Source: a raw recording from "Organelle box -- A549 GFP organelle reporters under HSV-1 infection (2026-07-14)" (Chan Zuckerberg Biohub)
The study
Live A549 human lung adenocarcinoma cells, one GFP-tagged organelle marker per well, are left uninfected or given mCherry-tagged herpes simplex virus 1 (HSV-1) at MOI 3 and imaged on a spinning-disk confocal every 3 h.

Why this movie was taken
It is one of 32 infected fields for this marker, with 18 uninfected fields for comparison; it was not chosen for what it shows. Top left: GFP, labelled EDC4 (P-bodies), but the name is doubtful: the pattern matches ATG101 (autophagosome formation sites) on other plates, so lines may have been swapped. Top right: label-free phase, one plane. Bottom left: viral mCherry, a reporter of infected cells, one plane. Bottom right: Hoechst (DNA), one plane. Seven frames, 0 to 18 h after virus was added; 0.351 µm per pixel. GFP is a maximum projection that may not span the cells' whole depth. Fluorescence has fixed contrast, gamma 0.7, and may saturate; there is no bleaching, drift or focus correction. Cells can move, divide or detach unseen between frames.

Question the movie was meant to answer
Do the GFP pattern, cell shape, nuclei and viral mCherry signal change over 18 h after virus is added, and if so when and in which cells?

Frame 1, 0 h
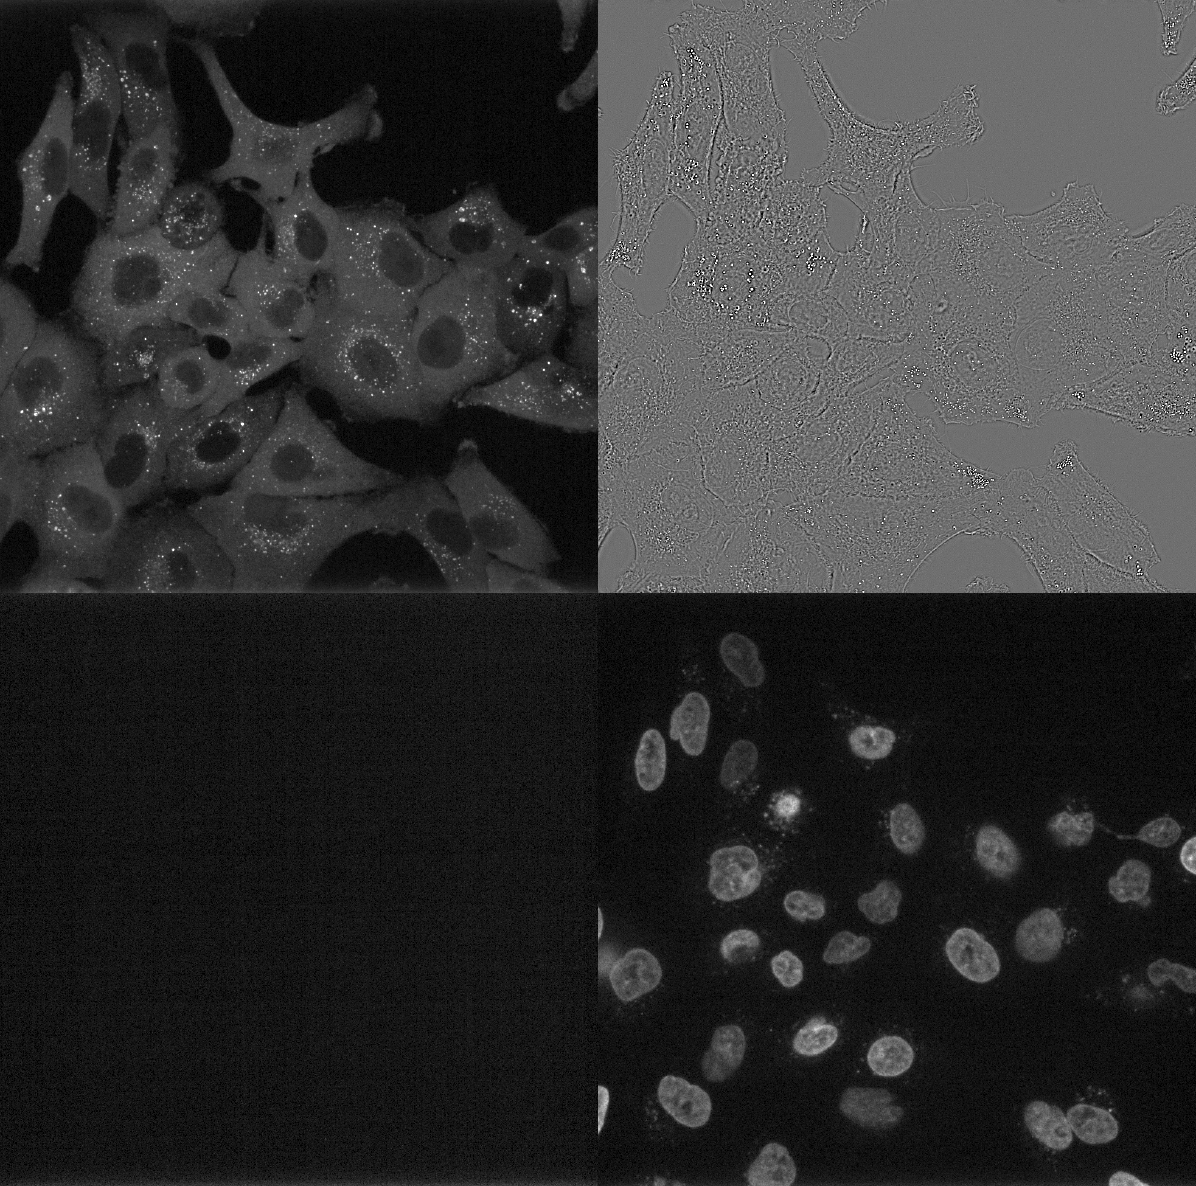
These A549 lung epithelial cells are at the starting point of infection: HSV-1 has just been added, and no cell shows mCherry above background. At MOI 3, random attachment would expose about 95% of cells to at least one infectious particle. From other work, HSV-1 delivers its capsid to a nuclear pore, expresses its genes in waves, replicates DNA in the nucleus and shuts down host mRNA and protein synthesis, so the reporter should lag entry by hours.

The cells are mostly flat and spread, joined in a loose island, with elongated cells at its edges. Their nuclei are mostly oval with textured chromatin and dark regions, probably nucleoli. One rounded cell already has compact, bright DNA; it may be dying or dividing, but it is too early to blame viral replication.

The GFP protein is diffuse in the cytoplasm, largely excluded from nuclei, and gathered into many puncta, often around the nucleus, with number and brightness varying between cells. If it is EDC4, the puncta are P-bodies, where mRNA-decapping factors and repressed mRNAs collect; if ATG101, they are sites where the ULK1 complex starts autophagosomes. The virus could disturb either system, so this uneven pattern is the baseline for each cell.

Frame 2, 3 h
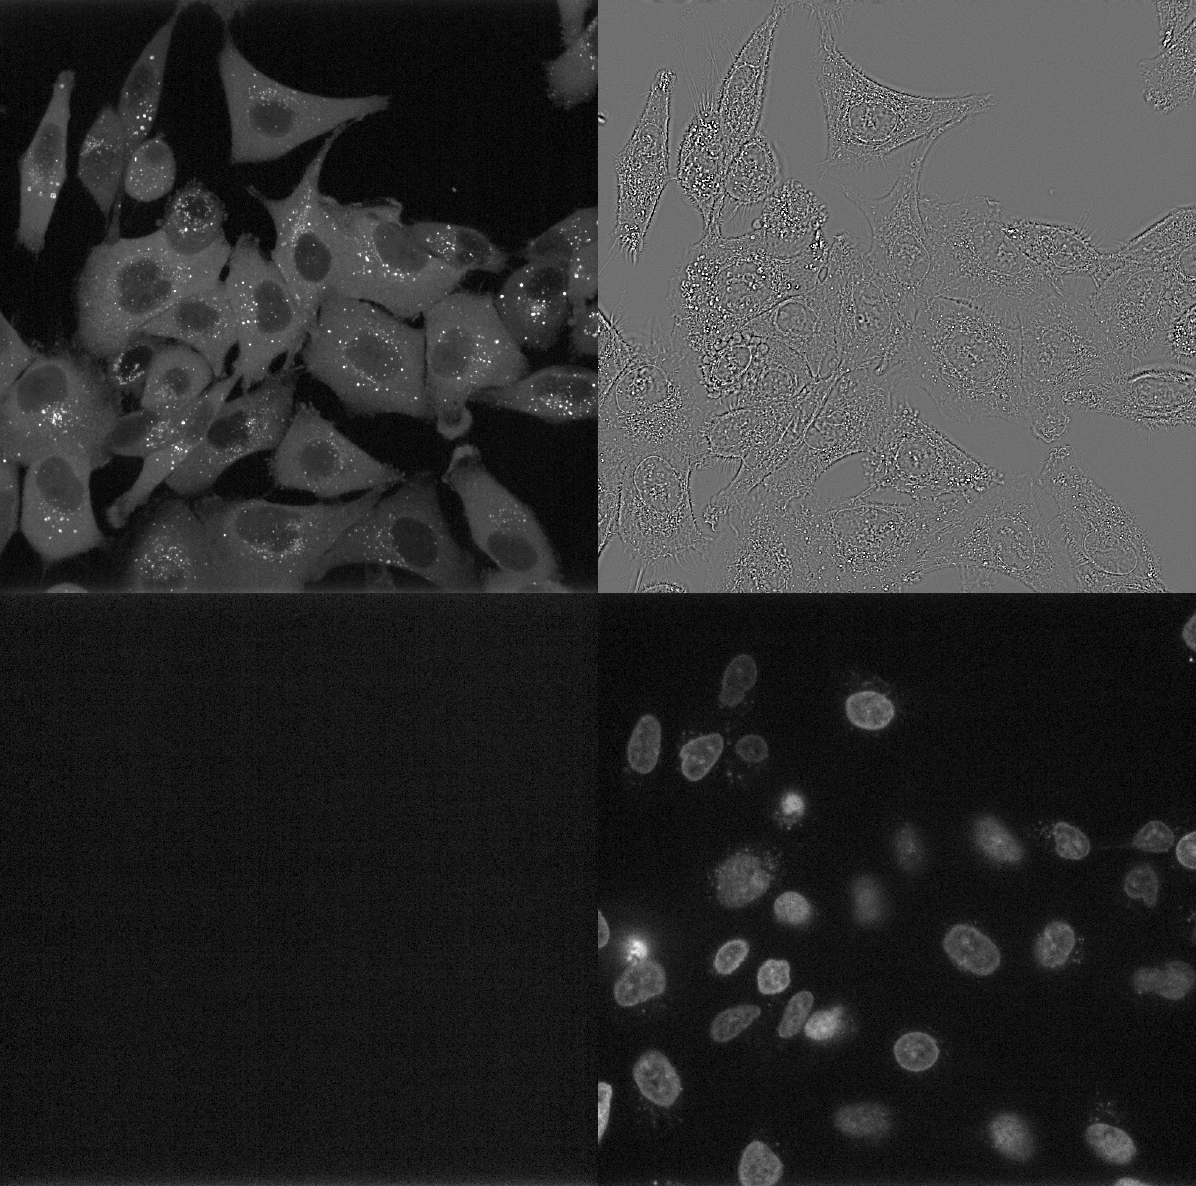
The cells are starting to pull in their edges and separate before any detectable viral reporter expression. Gaps have opened through the island, several flat cells now have narrower outlines with spiky or tapered margins, and one spread cell at its upper left has rounded up, with a smaller nuclear profile. The area the cells cover has fallen by about 7%, whereas two uninfected fields spread by 8 to 15% over the same 3 h. Early infection could be weakening adhesion and the actin cytoskeleton, but the loss is small and varies between infected fields, so local migration or a response to virus addition remains possible. mCherry is still at background, which does not rule out entry or early viral gene expression.

In two large central cells the GFP puncta keep much the same number and size, but the brightest have become about 1.6 times brighter. P-bodies or ATG101 sites could be recruiting more protein; cell thickening and focus may contribute.

The cell that began rounded keeps its compact DNA, now with a ragged margin. Three hours is long for mitosis, so it is probably dying, from a cause that predates infection.

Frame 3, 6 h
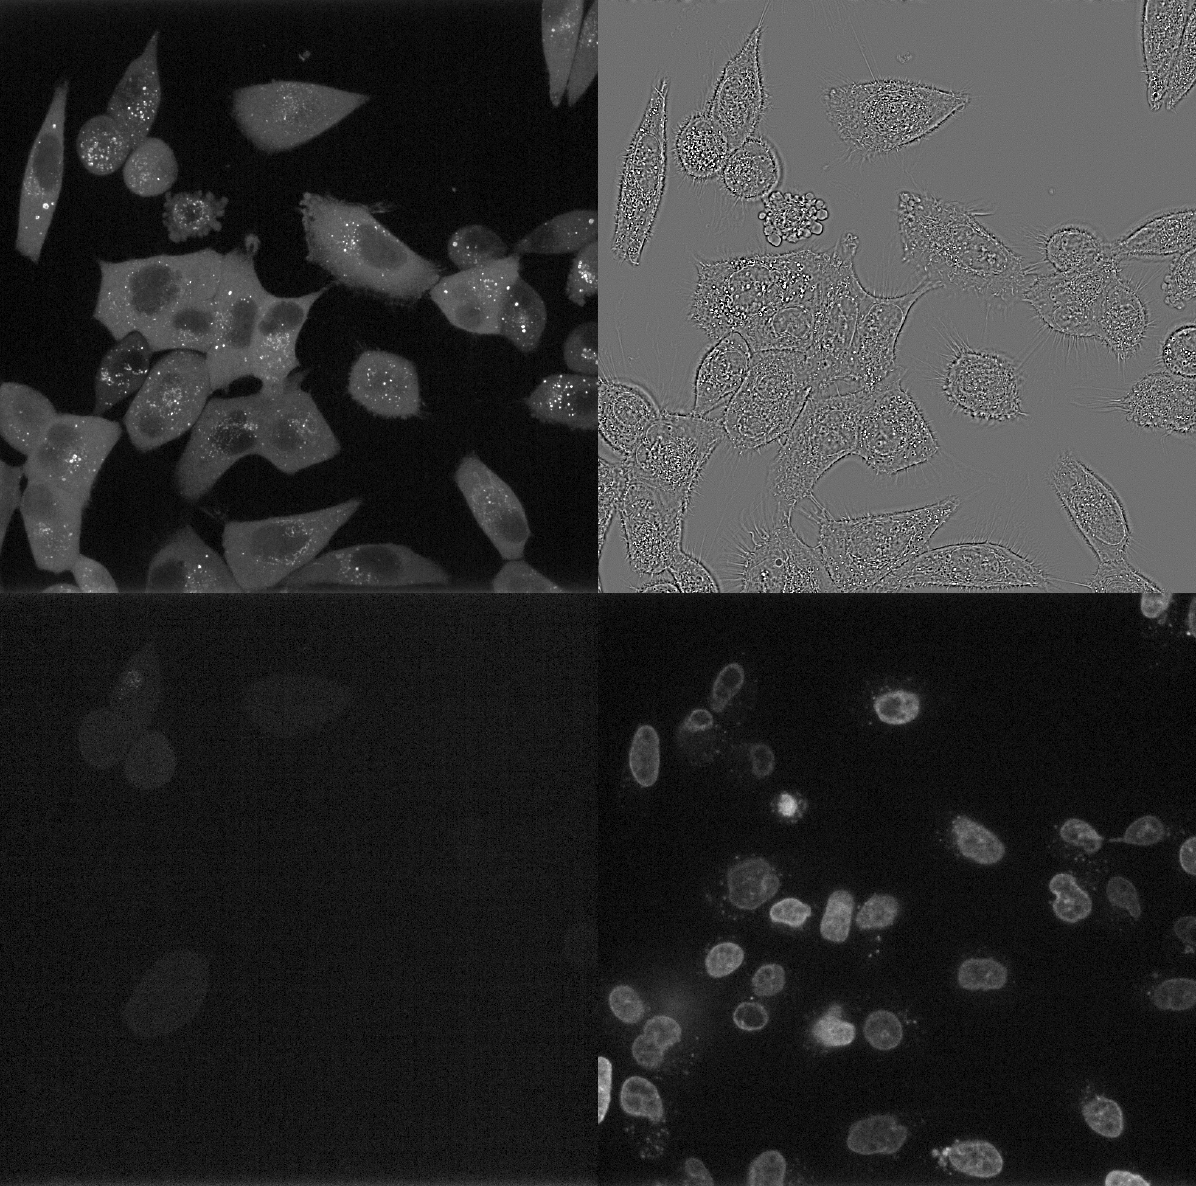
The cells are now contracting strongly, and viral gene expression has become detectable in at least five of them: the tapered cell and its two rounded neighbours at the upper left, the lone spindle-shaped cell at the top, and an oval cell in the island. Their mCherry is dim and mostly cell-wide. The upper-left nuclei and one of the oval cell's two nuclei have a Hoechst-rich rim around a darker interior, while the top cell's nucleus only has dark pockets. This is as expected if viral replication compartments are pushing host chromatin outward, though those compartments are not labelled here.

Retraction is much wider than reporter expression. The cells cover about a third less area than at 3 h, while two uninfected fields continue to spread, so infection is the likelier cause. The polygonal cell right of centre has shrunk into an isolated, spiky cell without detectable mCherry; it may be infected but earlier in the cycle, or responding to something else.

GFP puncta do not change uniformly: the two rounded cells still have many. The top cell has lost its clear nuclear shadow, perhaps because a thicker cell puts cytoplasm over the nucleus in projection.

The cell with compact DNA is now blebbing without mCherry, which strengthens the case for apoptosis.

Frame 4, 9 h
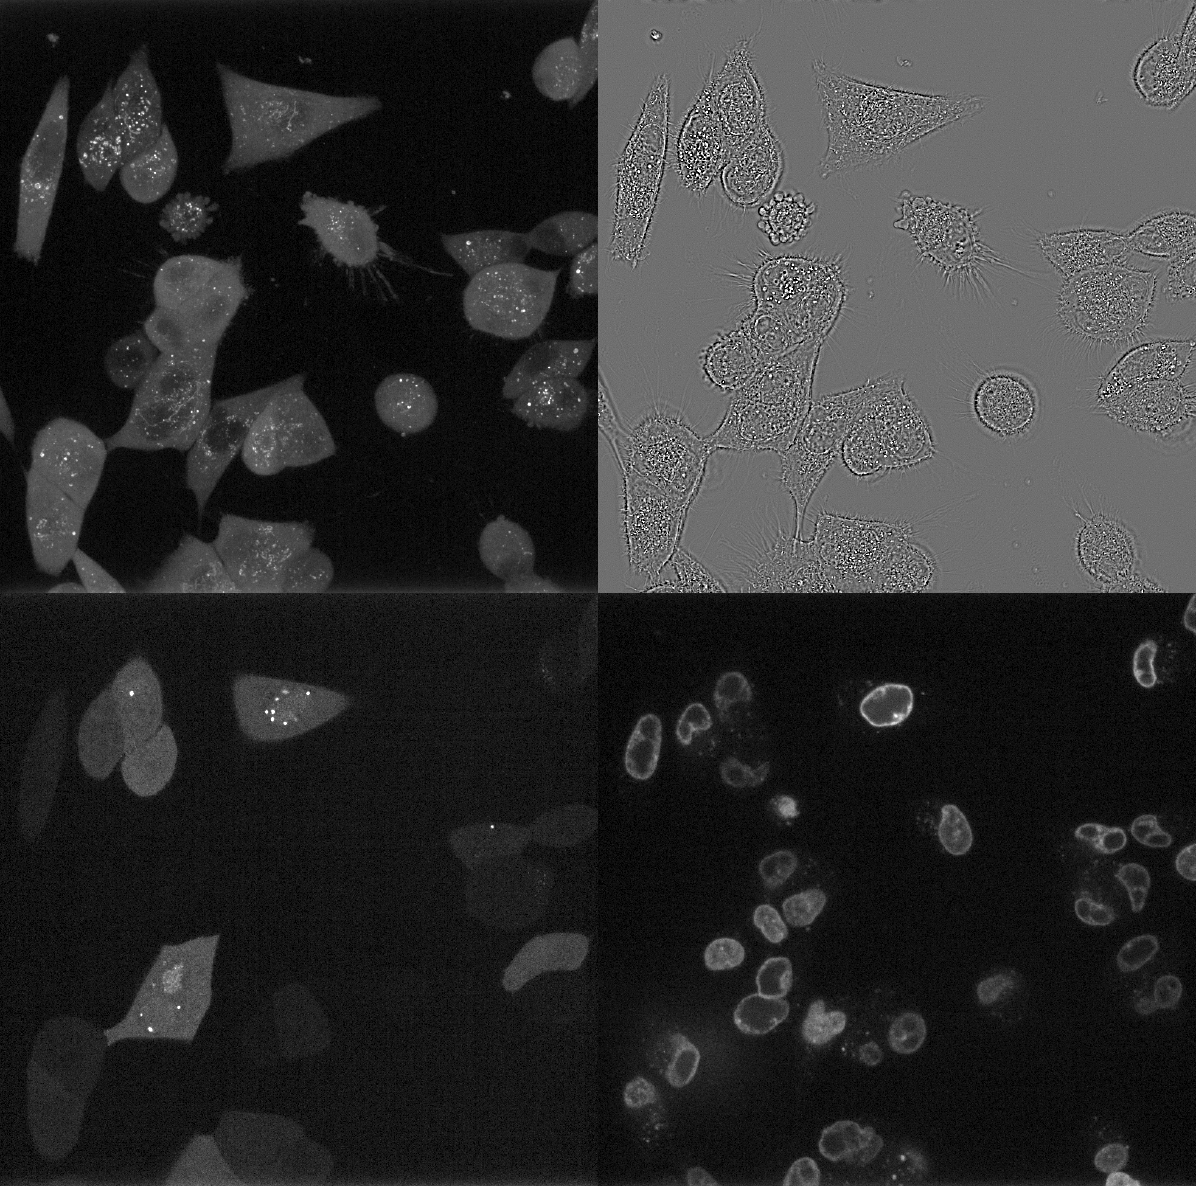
Infection is moving into stronger viral expression: the first reporter-positive cells have brightened, and mCherry now fills over half of the cell-covered area. It is dim in the left-edge spindle cell, the lower-left pair and most of the right-hand cluster, but one cell in that cluster is already nearly as bright as the early starters. This staggered onset could reflect differences in viral dose, entry time or host permissiveness; even at MOI 5, onset times in other cells vary by more than 3 h (PMC5671993).

The virus is remodelling many nuclei: about half now show Hoechst-rich rims around dark interiors, including the left spindle cell and the right-hand cluster. The top nucleus is clearest, enlarged with a sharp rim, strengthening the case for replication compartments displacing chromatin. Its mCherry is enriched over the cytoplasm, and bright foci overlie nuclei here and in the tapered and binucleate island cells. They could be viral protein accumulations or capsid assembly sites, but the tagged protein is not specified; tagged-capsid-protein aggregates in other work often lacked capsids (PMC3432071).

Retraction does not track the reporter. The strongly positive top cell remains spread, while the isolated spiky cell has become spherical, and a cell above it has shrunk back on retraction fibres, neither with clear mCherry. The two earlier rounded cells have elongated, so their rounding was not terminal.

GFP puncta persist in positive cells, often as fine perinuclear chains in the top and island cells.

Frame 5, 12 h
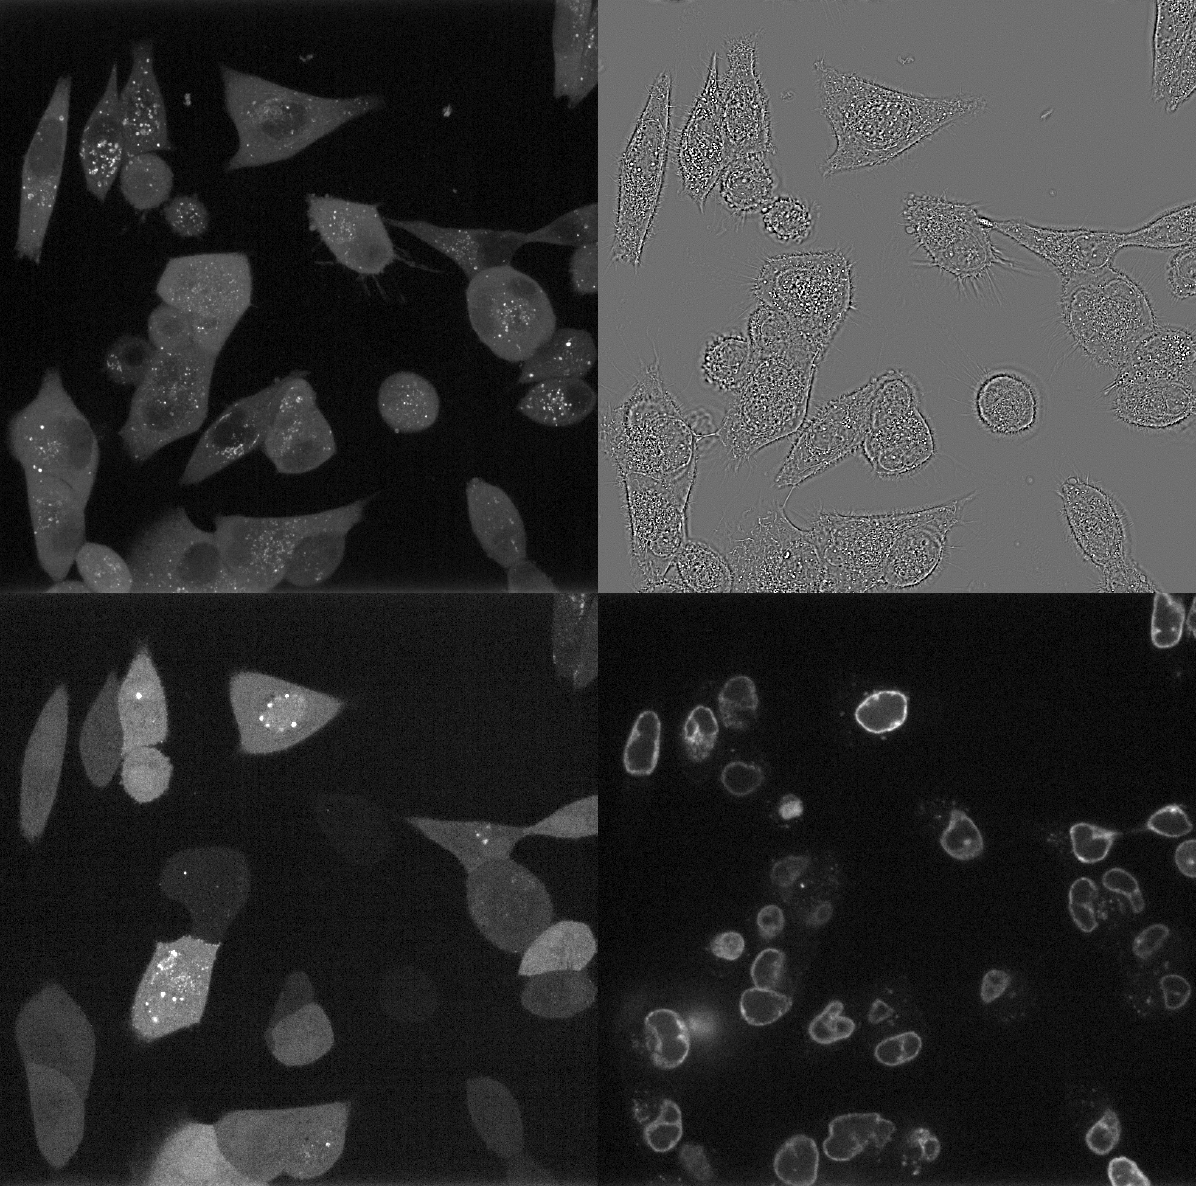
Viral expression has now reached most of the field, about 80% of the cell-covered area, and early positive cells continue to brighten. Faint mCherry in the spherical cell and the upper island cell, both contracted earlier without a clear signal, supports delayed infection there, though not that infection caused the contraction. The blebbing cell remains negative, consistent with death before productive expression.

The virus appears to be expanding its nuclear factories: Hoechst-rich rims around darker interiors have spread to the lower-left pair and cells along the island's lower edge, and sharpened in the right-hand cluster, bringing about two-thirds of nuclei to this state. The top cell's mCherry stays about 1.4 times stronger in the nucleus than in the cytoplasm, with its foci now near the nuclear edge; the binucleate island cell has gained many foci and granules. Viral protein accumulation or particle assembly could explain both. Beads of mCherry have appeared along part of the border between two upper-right cells.

GFP puncta respond unevenly: they fade in the rounded upper-left cell and become less chain-like in the island cell, yet remain bright in neighbours. Rounding is not universal either; a positive right-hand cell has extended a long process. A thin DNA thread still joins that cell's nucleus to its neighbour's, as it did at 0 h, probably a chromatin bridge from a division that predates infection.

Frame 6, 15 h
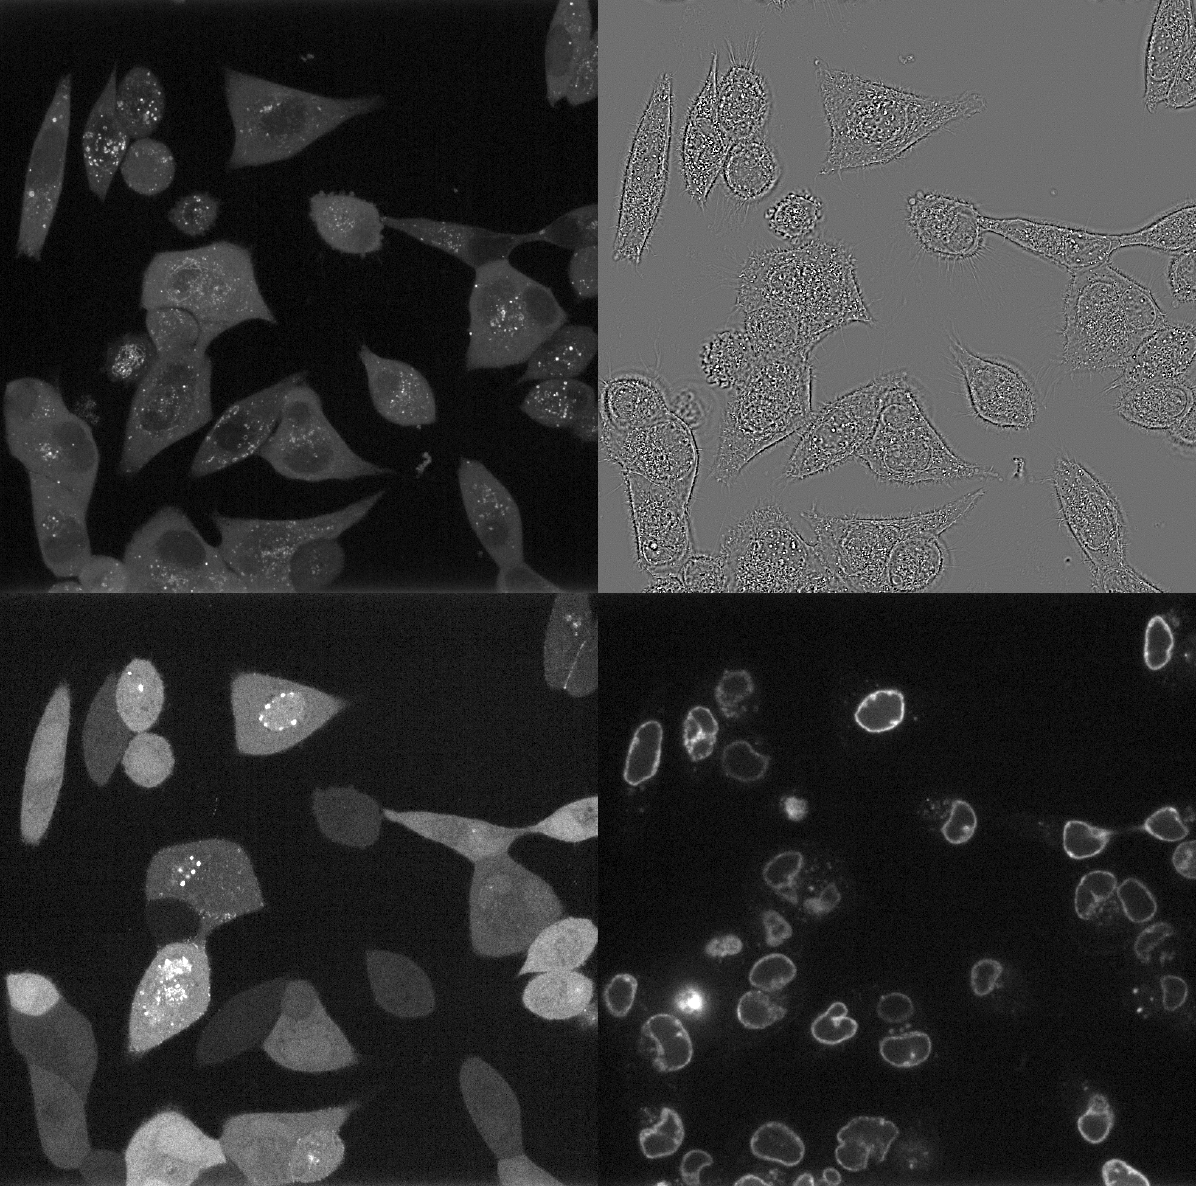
The most advanced cells are accumulating late-looking viral deposits, possibly assembly sites, while late starters catch up. The upper island cell, barely positive at 12 h, now has a cluster of mCherry foci over its nucleus and fine granules along its lower margin; the beads between two upper-right cells have become a bright, nearly continuous line. In other work HSV-1 particles accumulate at cell contacts (PMC10883806), so these may be virions or viral proteins trafficking there. The binucleate island cell has packed granules over and between its nuclei, probably sites of viral protein accumulation or assembly.

Cell shape still does not report infection stage: the spherical cell has respread as its mCherry rises, whereas the tapered cell has shortened to an oval and the central cell that trailed retraction fibres is rounding up.

The GFP protein responds cell by cell. The top cell loses many perinuclear puncta, from about 60 to 40, and its nuclear shadow deepens, but the upper island cell's puncta brighten and gather around its nucleus. A small cell on the island's left flank has shrunk, with clumped chromatin, a ragged margin and bright, tangled GFP, but almost no mCherry; it is probably dying.

The blebbing cell's interior remains mCherry-negative, but a few mCherry specks now lie along its edge, probably virus material from neighbours.

